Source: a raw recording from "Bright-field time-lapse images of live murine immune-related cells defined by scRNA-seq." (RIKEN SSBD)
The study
The depositors filmed single live mouse cells in bright field, then isolated each with an automated cell picker and assigned its type by single-cell RNA sequencing. One set covers three cell lines (T cell, leukemia, hematopoietic progenitor); the other covers primary blood CD4+ T, CD8+ T and B cells.

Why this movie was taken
It is one of many recordings in a collection pairing live-cell images with sequencing-defined types, and was not chosen for any event. The cell is from the leukemia line; the three lines were apparently imaged as a mixture (inferred from the file name). Greyscale transmitted light, Nikon Ti2-E, 20x objective, one focal plane, no fluorescent marker: brightness is optical contrast and depends on focus. There are 30 frames, 1 min apart, 0 to 29 min, in a single 32 x 32 µm panel (0.08 µm per pixel after 4x enlargement, so fine detail is limited). The crop appears re-centred on the cell in each frame, so travel across the dish cannot be measured. No treatment, stimulus or control is recorded; medium, temperature and substrate are unknown. No frames were dropped or averaged.

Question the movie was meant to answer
What do the shape, outline and internal texture of this cell look like over 29 min, and do they change?

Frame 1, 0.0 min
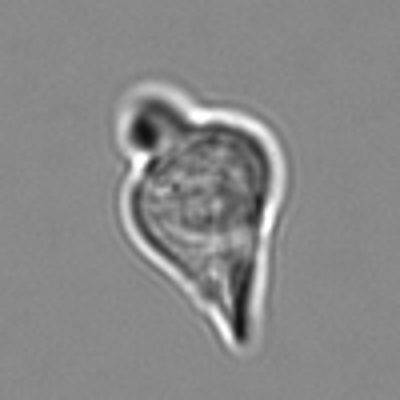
This is a single living mouse leukemia-line cell, a blood-lineage cell whose outline is set by the tension of its actin-myosin cortex beneath the membrane, by internal pressure, and by any grip on the substrate. In other leukocytes, a relaxed suspended cell is nearly round, whereas local actin assembly pushes out protrusions, weak cortex lets blebs swell, and myosin contraction gathers a narrow rear called a uropod. The recording asks, without any known stimulus, how stable this cell's shape and interior are over half an hour.

At the start the cell is clearly polarized. Its body, about 12 µm wide, tapers to a pointed process, and a rounded knob bulges from the roughly opposite end through a slight neck, so the whole cell spans about 20 µm. The taper probably reflects cortical contraction or an adhesion holding the tip; the knob could be a bleb, a leading protrusion or a lifted lobe. One frame cannot say which end leads. The large rounded, mottled region filling the body is probably the nucleus, leaving granular cytoplasm mainly toward the taper. The smooth, continuous border argues against gross rupture. The dark knob and tip may be thicker or out of focus, so their darkness does not reveal their contents.

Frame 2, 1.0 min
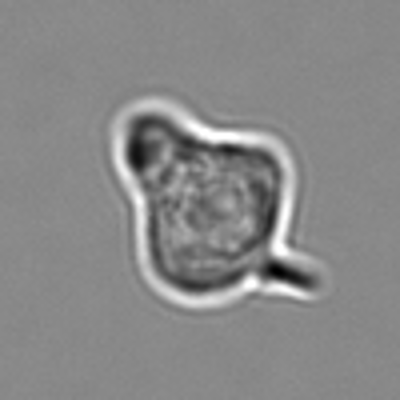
The cell is actively remodelling its cortex: within a minute it draws most of the broad taper into the body, leaving a narrow process about 5 µm long that joins at a sharp angle. Actomyosin contraction could squeeze cytoplasm out of the taper and leave a thin stalk, and a retraction fibre held by an adhesion while the body pulls away would look the same. If this is the same process, its tip has swung roughly 35-40° around the body, and the stalk itself points in a still more different direction. Because the crop follows the cell, an anchored tip with the body pivoting around it is as likely as a free process swinging, and the stalk does not show whether this end is front or rear.

The knob has widened and its neck has opened on one side, so it now merges with the body as a blunt lobe with granular cytoplasm at its base. That suggests cytoplasm flowing into a protrusion, or a bleb being reabsorbed. The probable nucleus still fills the body, and the intact border and quick reshaping suggest a live, contractile cell.

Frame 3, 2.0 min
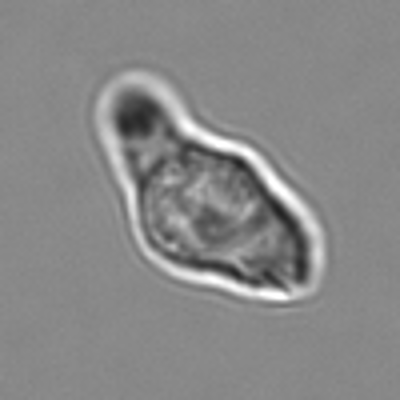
The cell is stretching its body along a single axis, and cytoplasm now fills the end where only a thin stalk stood a minute ago. The separate stalk is gone. A broad, blunt taper takes its place, with short dark streaks near its tip that may be folds or the old stalk lying against a new protrusion. Actin-driven spreading around an anchored process, or pressure pushing cytoplasm back into it, would explain this. The end-to-end span grows by only about 1 µm, to 21-22 µm, because the stalk already reached nearly that far: the change is mainly filling of an existing reach rather than a long new extension.

At the opposite end the knob has lengthened into a finger-like lobe, while the body narrows to roughly 10 µm across its axis. Volume displaced from the body probably feeds both ends. The knob's persistence and growth fit a sustained protrusion better than a bleb being reabsorbed. The probable nucleus stays behind in the body, its curved edge near the knob's base now clearer. Which end leads remains unresolved.

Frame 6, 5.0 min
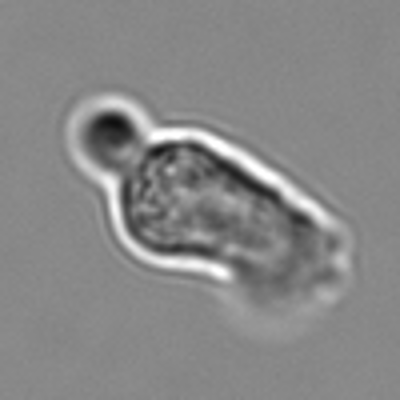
The cell takes on the layout of a front and a rear, after first drawing in slightly. At 3 min it shortens to about 20 µm while its former tapered end and the adjoining flank sprout short spikes and ruffles. A rounded veil follows at 4 min, and by 5 min this has become a broad, faint-edged fan, with the largest extension in the last minute. Branched actin pushing out a thin lamellipodium fits this best, although a ruffle lifted out of focus would also fade.

At the opposite end, the knob is first a broad-necked lobe, then constricts sharply at its base into a ball about 4 µm wide, as expected if myosin tightens the cortex there. Coarse granules crowd the body beside it, while the cell lengthens to about 24-25 µm and narrows, its mottled contents stretching toward the fan. The nuclear outline, clear at 4 min, is lost, so the nucleus may be deforming or shifting forward.

The knob now resembles a uropod and the opposite end a front. Actual migration cannot be confirmed in a re-centred crop.

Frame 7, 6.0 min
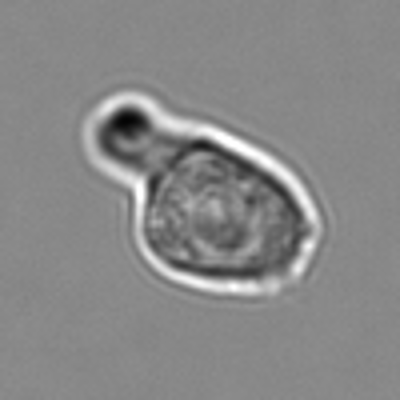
The cell pulls in its front: the broad fan that spread up to 5 min is gone within a minute, leaving a blunt end with a few small, bright irregularities. The cell shortens from about 24-25 to 19-21 µm while its body widens by about 1 µm, so cytoplasm has probably returned to the body. Loss of front adhesion or actin assembly, with myosin pulling the edge back, would explain this. A lifted ruffle folding back could contribute, but would not by itself explain the rounder body.

The opposite knob persists, but its tight neck has opened into a short, broad stalk, so the constriction there was reversible. A curved boundary still separates stalk from body and may be the nuclear edge or cortex. Granules are less crowded beside it, and a rounded contour about 6 µm across, perhaps part of the nucleus, appears mid-body.

The knob end is so far the stable one, and the fan was transient.

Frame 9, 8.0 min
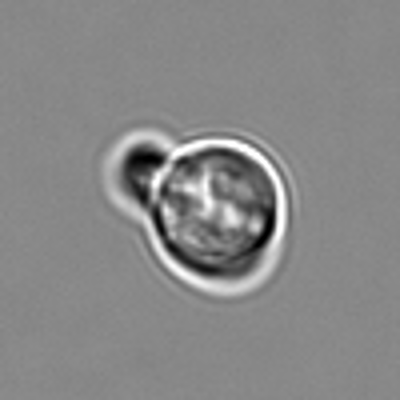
The cell finishes withdrawing its former front and rounds up, probably because cortical tension now outweighs protrusion and whatever adhesion remained. By 7 min, the blunt end has rounded, leaving a spike about 3 µm long, and streaks in the cytoplasm converge on its base. This fits a last tether or retraction fibre under tension, though gathered membrane would look similar. By 8 min the spike is gone, and the cell's span has dropped from about 21 to 15 µm. The body is nearly circular and its projected area smaller, so it has probably become taller rather than lost volume.

The knob survives but now sits tight against the body, blurred, with a bright body edge crossing its base. The cell may have pulled it in or tipped so that body and knob overlap at different heights; a closed neck is less certain. A soft crescent away from the knob also suggests an out-of-focus lobe. Internal patches brighten abruptly, but rounding and focus could cause this, and the nucleus cannot be traced.

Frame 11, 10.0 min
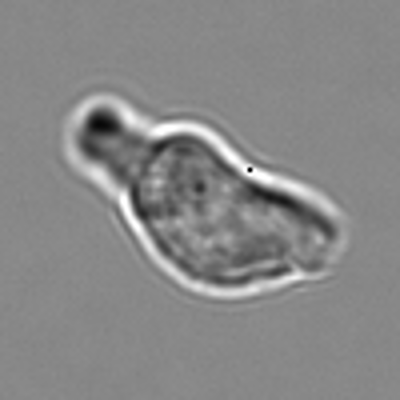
The cell breaks out of its rounded pause and protrudes again on the side opposite the knob, suggesting that its polarity outlasted the rounding. By 9 min it has thrown out a thin, two-lobed veil reaching about 4-5 µm beyond a still compact body. The veil's faint, textured interior and uneven margin fit an actin-rich lamellipodium better than a smooth pressure-driven bleb, though the sharp body edge behind it leaves blebbing possible.

By 10 min thick, granular cytoplasm fills a broad taper there, leaving only a small pale cap, while the lower lobe of the veil is gone. Probably the body flowed into the part that held and the rest retracted. The body also stretched toward the fan at 5 min, but here the contents reach almost to the tip.

The knob is drawn out on a broad stalk, and the cell spans about 23-24 µm, as expected if the rear lags or stays anchored. This open connection favours overlap over a closed neck at 8 min. A small dark spot mid-body could be a nucleolus or a granule.

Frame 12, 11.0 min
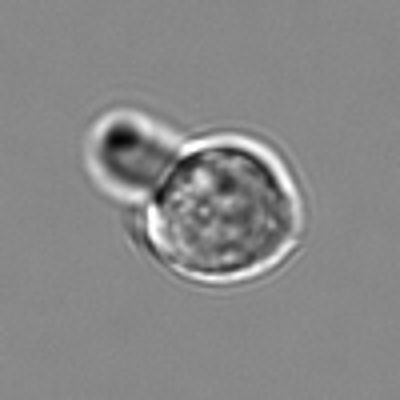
The cell retracts again: within a minute it withdraws the granular taper it had just filled, and its span falls from about 24 to 18-19 µm. The body rounds to about 11 µm across, with only a slight corner left where the front was. This second collapse, much like that of 6-8 min, suggests alternating protrusion and cortical contraction, probably with too little adhesion or sustained actin assembly to hold a front. Filling with cytoplasm at 10 min therefore did not make that advance stable.

The knob persists, about 4-5 µm wide, and joins the body at nearly full width. The dark edge across its base is more likely the rounded body bulging against or over it than a closed neck. Beside the base, a faint flap about 1-2 µm deep has appeared, perhaps a small new veil or out-of-focus membrane fold.

Internal patches sharpen again with rounding, as at 8 min, so thickness and focus probably explain much of that change. The mid-body dark spot may be the one seen at 10 min, but its identity remains uncertain.

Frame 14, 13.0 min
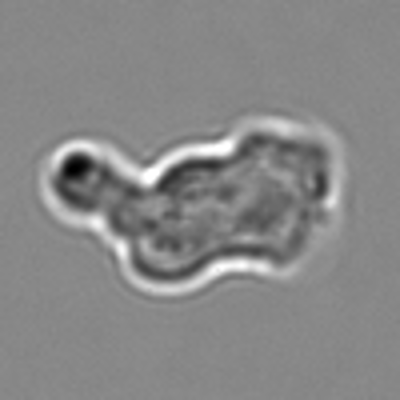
The cell starts a third advance from the same end, so its polarity has now outlasted two collapses. By 12 min the slight corner left at 11 min has swelled into a thick, dark-edged lobe about 4 µm long, while the body is still round. This start fits pressure pushing cytoplasm through a locally weak cortex better than the thin veil of 9 min did, though actin could also drive it.

By 13 min the lobe has become a broad front about 10-11 µm wide, with uneven corners and a faint leading margin, suggesting that actin-driven spreading has joined in. The body has emptied into it, narrowing to a waist of about 8-9 µm, as the cell lengthens to about 23 µm. Cortical tension probably squeezes the contents forward. The nuclear outline is lost. Knob and front swing round together, turning the whole cell axis by about 20° within the minute, so the polarity axis can rotate while its two ends stay opposite each other.

The knob trails on an open stalk containing granular cytoplasm, and the edge across its base has disappeared, supporting overlap rather than a closed neck. The small flap is gone by 12 min, so it was transient.

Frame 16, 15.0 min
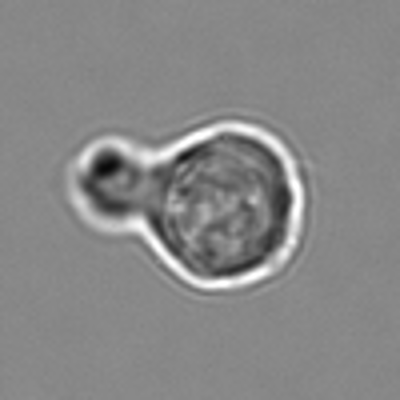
The cell's third advance collapses as abruptly as the first two. Between 13 and 14 min the broad front and waist vanish and the span falls from about 23 to 18 µm, probably because myosin contraction outpaces actin assembly and adhesion at the front. The contents are not immediately gathered into a sphere: at 14 min the body is wider across its axis than along it, with a small corner on one flank and a smooth lobe on the other, perhaps leftovers of the spread front. By 15 min both are absorbed and the body is nearly round, about 11-12 µm across.

A curved inner contour now encloses mottled material 8-10 µm wide, leaving a darker rim toward the former front. This is probably the nucleus, visible again in a thicker, rounder body. Whether it had been deformed in the elongated cell cannot be told, because its outline was lost there, and focus and cell thickness could create a similar boundary.

The knob persists through the collapse. Its base broadens by 15 min and the body's flanks run straight into it, as expected of a cortex under tension across an open connection.

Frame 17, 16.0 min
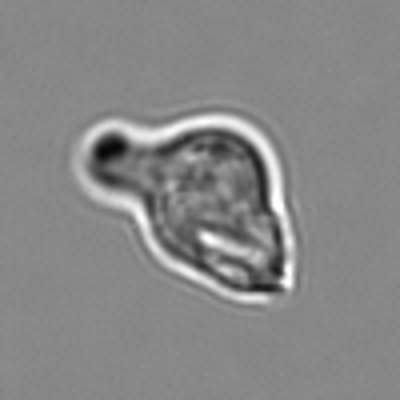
The cell launches a fourth advance from its former front, only a minute or so after rounding up, but this time skewed toward one flank. A wedge now tapers to a sharp corner roughly 25-30° off the line from knob to body, lengthening the cell from about 18-19 to 21 µm. A small step in the outline marks where the wedge leaves the still rounded body. Front polarity is therefore retained, but the exact site of protrusion can shift.

Bright and dark streaks up to about 5 µm long run through the wedge toward its corner. They are probably ridges or folds in its membrane, raised by actin ruffling or by tension on an adhering tip, though internal fibres cannot be excluded. The angular edges favour actin or adhesion over a simple pressure-driven bleb.

The nuclear-looking contour fades toward the wedge but persists near the knob, so the nucleus probably remains behind, perhaps deforming. The knob and its open stalk narrow slightly, perhaps as some contents shift forward.

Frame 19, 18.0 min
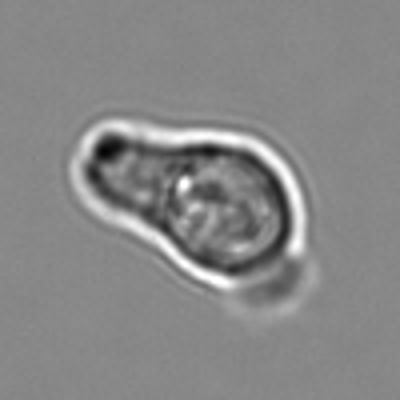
The cell loses its fourth wedge, passes through an angular, contracting shape, and may then start a fifth protrusion. By 17 min the wedge has been gathered into a broad, cornered body, with a thin margin on one flank, a sharp corner on the other and faint threads trailing about 3 µm beyond the front. The cell's outline area falls slightly rather than rising, so this is probably withdrawal more than spreading: the threads and margin may be retraction fibres, folds or remnants left where the wedge pulled back, although a little new actin-driven edge on one flank is possible.

By 18 min the body is a compact oval about 10 µm wide, and a blurred, smooth cap projects about 3 µm from the front. A lifted lamellipodium or a bleb would both fit, since the body edge stays sharp behind it. Behind the body, granular cytoplasm fills a widened stalk and the neck almost disappears, probably as contraction also squeezes contents rearward. The knob end therefore keeps its position but not its shape.

A rounded, mottled contour 8-9 µm across, probably the nucleus, is clear again; the bright spot at its rear edge could be a granule or vacuole.

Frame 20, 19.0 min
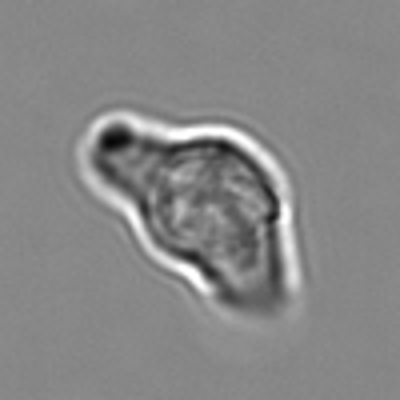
The cell commits its fifth protrusion: the contents of the body flow into the blurred cap seen at 18 min, turning it into a thick, granular front about 5-6 µm wide. The sharp body edge behind the cap is gone, but a dark notch remains on one flank, probably where the old cortex still meets the new lobe. In blebbing cells a new cortex forms under the bulging membrane while the old one is degraded (PMC12699424), which would let cytoplasm in, and this sequence fits that. Beyond the thick front, however, a very faint, pale apron now reaches about 2-3 µm further. It suggests a thin or lifted veil leading the contents, so body cytoplasm advancing under an actin-driven lamellipodium, as proposed at 9-10 min, remains equally possible.

The overall span stays near 21 µm, so this minute is mostly redistribution of contents rather than lengthening. The stalk narrows and loses much of its granular filling, so cytoplasm squeezed rearward at 18 min has probably moved forward again while the knob persists.

The nuclear-looking contour keeps its curved rear edge but opens toward the front, perhaps as the nucleus deforms. The bright spot is gone, so it was probably a focus-dependent granule or vacuole.

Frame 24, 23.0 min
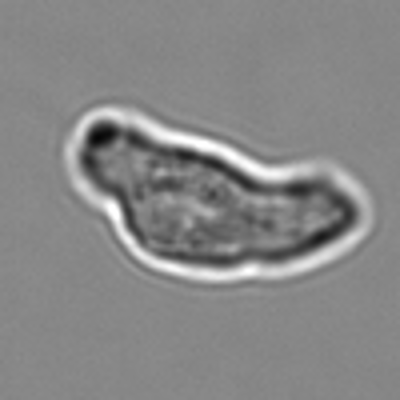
The cell abandons its fifth advance and builds a sixth along a different axis, apparently refilling a thin process with cytoplasm. By 20 min it bulges to both flanks, about 16-17 µm across, as if two fronts compete. By 21 min both are gathered into an oval body, probably by cortical contraction.

A faint thread visible at 20 min, between the two lobes, is followed by a forked process about 4 µm long at 21 min and a thick-based spike at 22 min. By 23 min a granular front about 7 µm wide fills that side and the cell spans about 23-24 µm. The process may be a retraction fibre holding an adhesion or new filopodia; either could guide the advance, much like the stalk refilling at 1-2 min. The front has swung roughly 30° relative to the knob, which persists, so rear position is more stable than front direction.

At 22 min, a smooth rounded contour about 5 µm across appears, perhaps a nuclear lobe or vacuole. Elongation then obscures it, probably as contents deform and shift forward.

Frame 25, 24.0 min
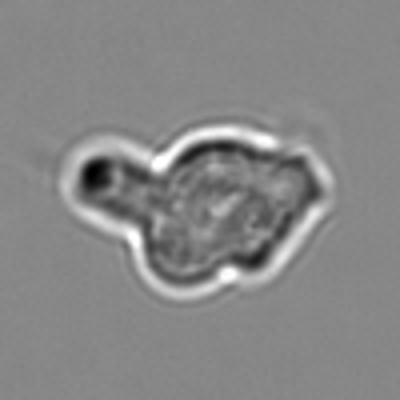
The cell pulls its sixth front partway back while tightening its rear, so contraction is again outpacing protrusion. The span falls from about 23-24 to 20-21 µm and the body rounds to about 11 µm across, probably as cytoplasm returns from the front. Unlike the collapses at 11 and 15 min, this one leaves a short, angular front. Nearly straight edges between its corners suggest membrane stretched between points that adhere or are held by actin, and argue against a simple bleb. A very faint, rounded veil also lies beyond one corner of this front, so some thin or lifted membrane is still extended while the bulk withdraws. The slight notch on one flank at 23 min has deepened, marking a sharper boundary between front and rounded body, perhaps from local cortical tension.

The knob now trails on a distinct open stalk about 5 µm wide, indented on both sides. Cortical constriction there would fit, but the body bulging beside the stalk would sharpen the neck too. A short, faint strand about 2 µm long runs out behind the knob, away from the body. It is probably a retraction fibre or a scrap of membrane being left behind, as expected at a trailing end that grips the substrate, though debris caught there is possible.

Faint curved contours around the mottled body contents suggest the nucleus is rounding again. A bright streak about 2-3 µm long inside could be a nuclear fold, but may only reflect focus.

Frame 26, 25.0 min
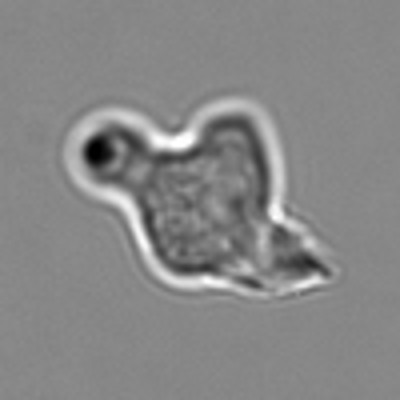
The cell splits its front into two unlike protrusions at once, roughly at right angles, recalling the competing flanks at 20 min. Opposite the knob, the short angular front is replaced by a thin, pointed veil about 5 µm long, crossed by dark streaks and set off from the granular body by a bright line. Actin pushing out a sheet, or membrane stretched toward an adhering tip, would fit. On one flank a smooth, rounded lobe about 5 µm wide bulges out, already filled with body contents. Pressure pushing cytoplasm through a weaker cortex is likelier there, although thick actin-driven spreading is possible.

The cell lengthens from about 20 to 23 µm, so the contraction at 24 min did not run on to full rounding. The deep flank notch smooths out, showing that constriction was brief. The knob keeps its place relative to the body on an open, broader-based stalk. The strand behind it is reduced to a faint, separate spot a few micrometres away, perhaps a remnant left as the rear let go. The nuclear-looking contours and bright streak are lost in mottled contents; a curved line inside the lobe could be nuclear edge or cortex.

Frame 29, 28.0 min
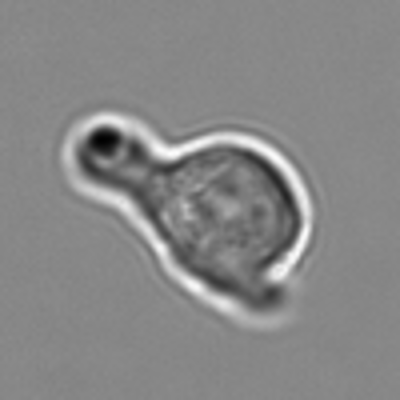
The cell collapses both competing protrusions, then launches another front along its long-standing axis, so neither of the 25 min pair becomes lasting. By 26 min the pointed veil is gone and only a shallow bulge remains of the flank lobe. The body is nearly round, about 10 µm across, with only a thin rim at its front, as expected if cortical contraction briefly wins again.

By 27 min a broad, blurred front reaches about 5 µm out opposite the knob, stretching the cell from about 17-19 to 23-25 µm. An even fainter, rounded veil extends past it, as at 19 min. The body edge is interrupted behind the front, so contents can probably enter. Its blur suggests it is lifted from the focal plane, and a lamellipodium or bleb could both fit, though the pale outer veil fits a thin sheet. By 28 min the front has shrunk to a stub skewed toward one flank, while the body swells smoothly beside it, probably with returned cytoplasm.

The knob persists on a longer, tapering open stalk. The rounded inner contour and bright patches at 26 min probably reflect the nucleus and greater cell thickness. A streak about 4 µm long at 28 min recalls the one at 24 min, making a nuclear fold somewhat more plausible.

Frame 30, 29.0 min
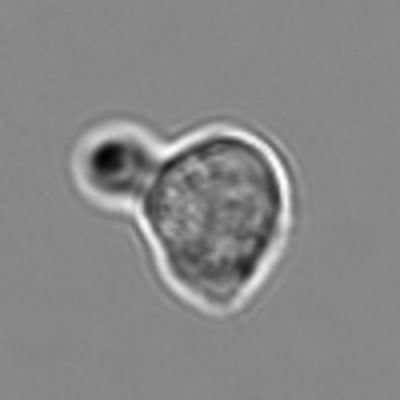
The cell withdraws its latest front and shortens its rear stalk in the same minute, so cortical contraction probably dominates again as the recording ends. The skewed stub and its notch merge into a blunt taper, leaving a dark patch on that flank that may be folded cortex or thick cytoplasm. The span falls from about 21-22 to 16-17 µm, but the body becomes a teardrop about 14 by 11 µm, pointing well off the knob-body line. Residual tension at an adhering tip, or a new protrusion, could keep it from rounding.

The knob now sits close to the body, with a body edge partly crossing its base; overlap is still likelier than separation. Coarse mottling fills the body and the 28 min streak is gone, weakening the case for a lasting nuclear fold.

Over 29 min, the knob end has outlasted every front. This fits a persistent rear, and the brief strand behind the knob at 24 min fits a trailing attachment, but whether the cell migrated remains unknown.

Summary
This leukemia-line cell kept a polarized shape while repeatedly rebuilding one end. Actin assembly and internal pressure probably pushed fronts out, and actomyosin contraction with weak adhesion probably brought them back; no marker showed these molecules. From 0 to 2 min the cell emptied and refilled a taper opposite a rounded knob. It then spread a thin fan, reaching about 24-25 µm at 5 min, and rounded to about 14-16 µm by 8 min. Further advances followed at 9-10, 12-13, 16, 18-19, 22-23 and 27 min, with competing protrusions at 20 and 25 min. Each lasted only a few minutes, even when granular cytoplasm had filled it. The cell ended as a teardrop about 16-17 µm in span at 29 min. The knob persisted throughout on a neck of changing width, fitting a uropod-like rear, and a short strand trailed behind it at 24 min. Knob and front could turn together: the cell axis swung about 20° between 12 and 13 min. The probable nucleus was usually clearest in compact bodies and lost in long ones, but it could not be traced at 8 min, when the cell was most rounded. Net migration could not be measured.

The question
The movie answers clearly for shape and outline, and partly for texture. The cell has a main body usually 10-12 µm wide, a persistent knob and a front that changes within a minute. Frames at 0, 6, 15, 23 and 29 min show the range: tapered, compact, nearly round, elongated and teardrop-shaped. The border stays continuous, without sign of rupture. The interior is mottled and granular, and its pattern changes: a rounded contour, probably nuclear, is visible at 6 and 15 min but not at 23 min. Focus and cell thickness change with shape, so texture cannot be assigned firmly to organelles. Three other leukemia-line cells from the same dataset are also strongly polarized or lobed and change shape from minute to minute, whereas one T-line and one progenitor cell stay nearly round. The restless shape may therefore be common in this line, but so few cells cannot establish it.

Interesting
1. The knob outlasts every front, including near-complete rounding at 8, 15 and 26 min. It could be a stable uropod that stores polarity, or simply an anchored or lifted lobe. Its width of about 4-5 µm is close to the few-micrometre uropods described in T cells (PMC2276041), and two other leukemia-line cells here trail longer strands from a similar end. I am confident it persists, but only moderately that it is a uropod. Labelling myosin, ezrin and CD44 and filming in an uncropped field would test this. Inhibiting ROCK, which in T cells can draw the uropod into a long attached tail (PMC2808253), should stretch the knob if it is one.

2. Fronts recur every few minutes and collapse even after cytoplasm enters. This could reflect an excitable actin-contractility cycle or failed adhesion. The recurrence is clear and its cause is not. The cell's length shows no regular period in these 30 frames, but T cells in a three-dimensional matrix oscillate about every 100 s (PMC9090490), which one frame per minute would barely resolve. Faster imaging of F-actin and myosin on adhesive and non-adhesive surfaces, with Arp2/3 or myosin inhibitors, would separate these.

3. Smooth lobes and caps (12, 18 and 25 min) alternate with thin veils (5 and 9 min), and at 19 and 27 min a very faint apron extends beyond a thicker front. The cell may therefore mix bleb-driven and actin-driven protrusion, even within one front. Confidence is low, because lifted membrane looks similar. Membrane and F-actin imaging in three dimensions could show whether a lobe initially lacks cortex.

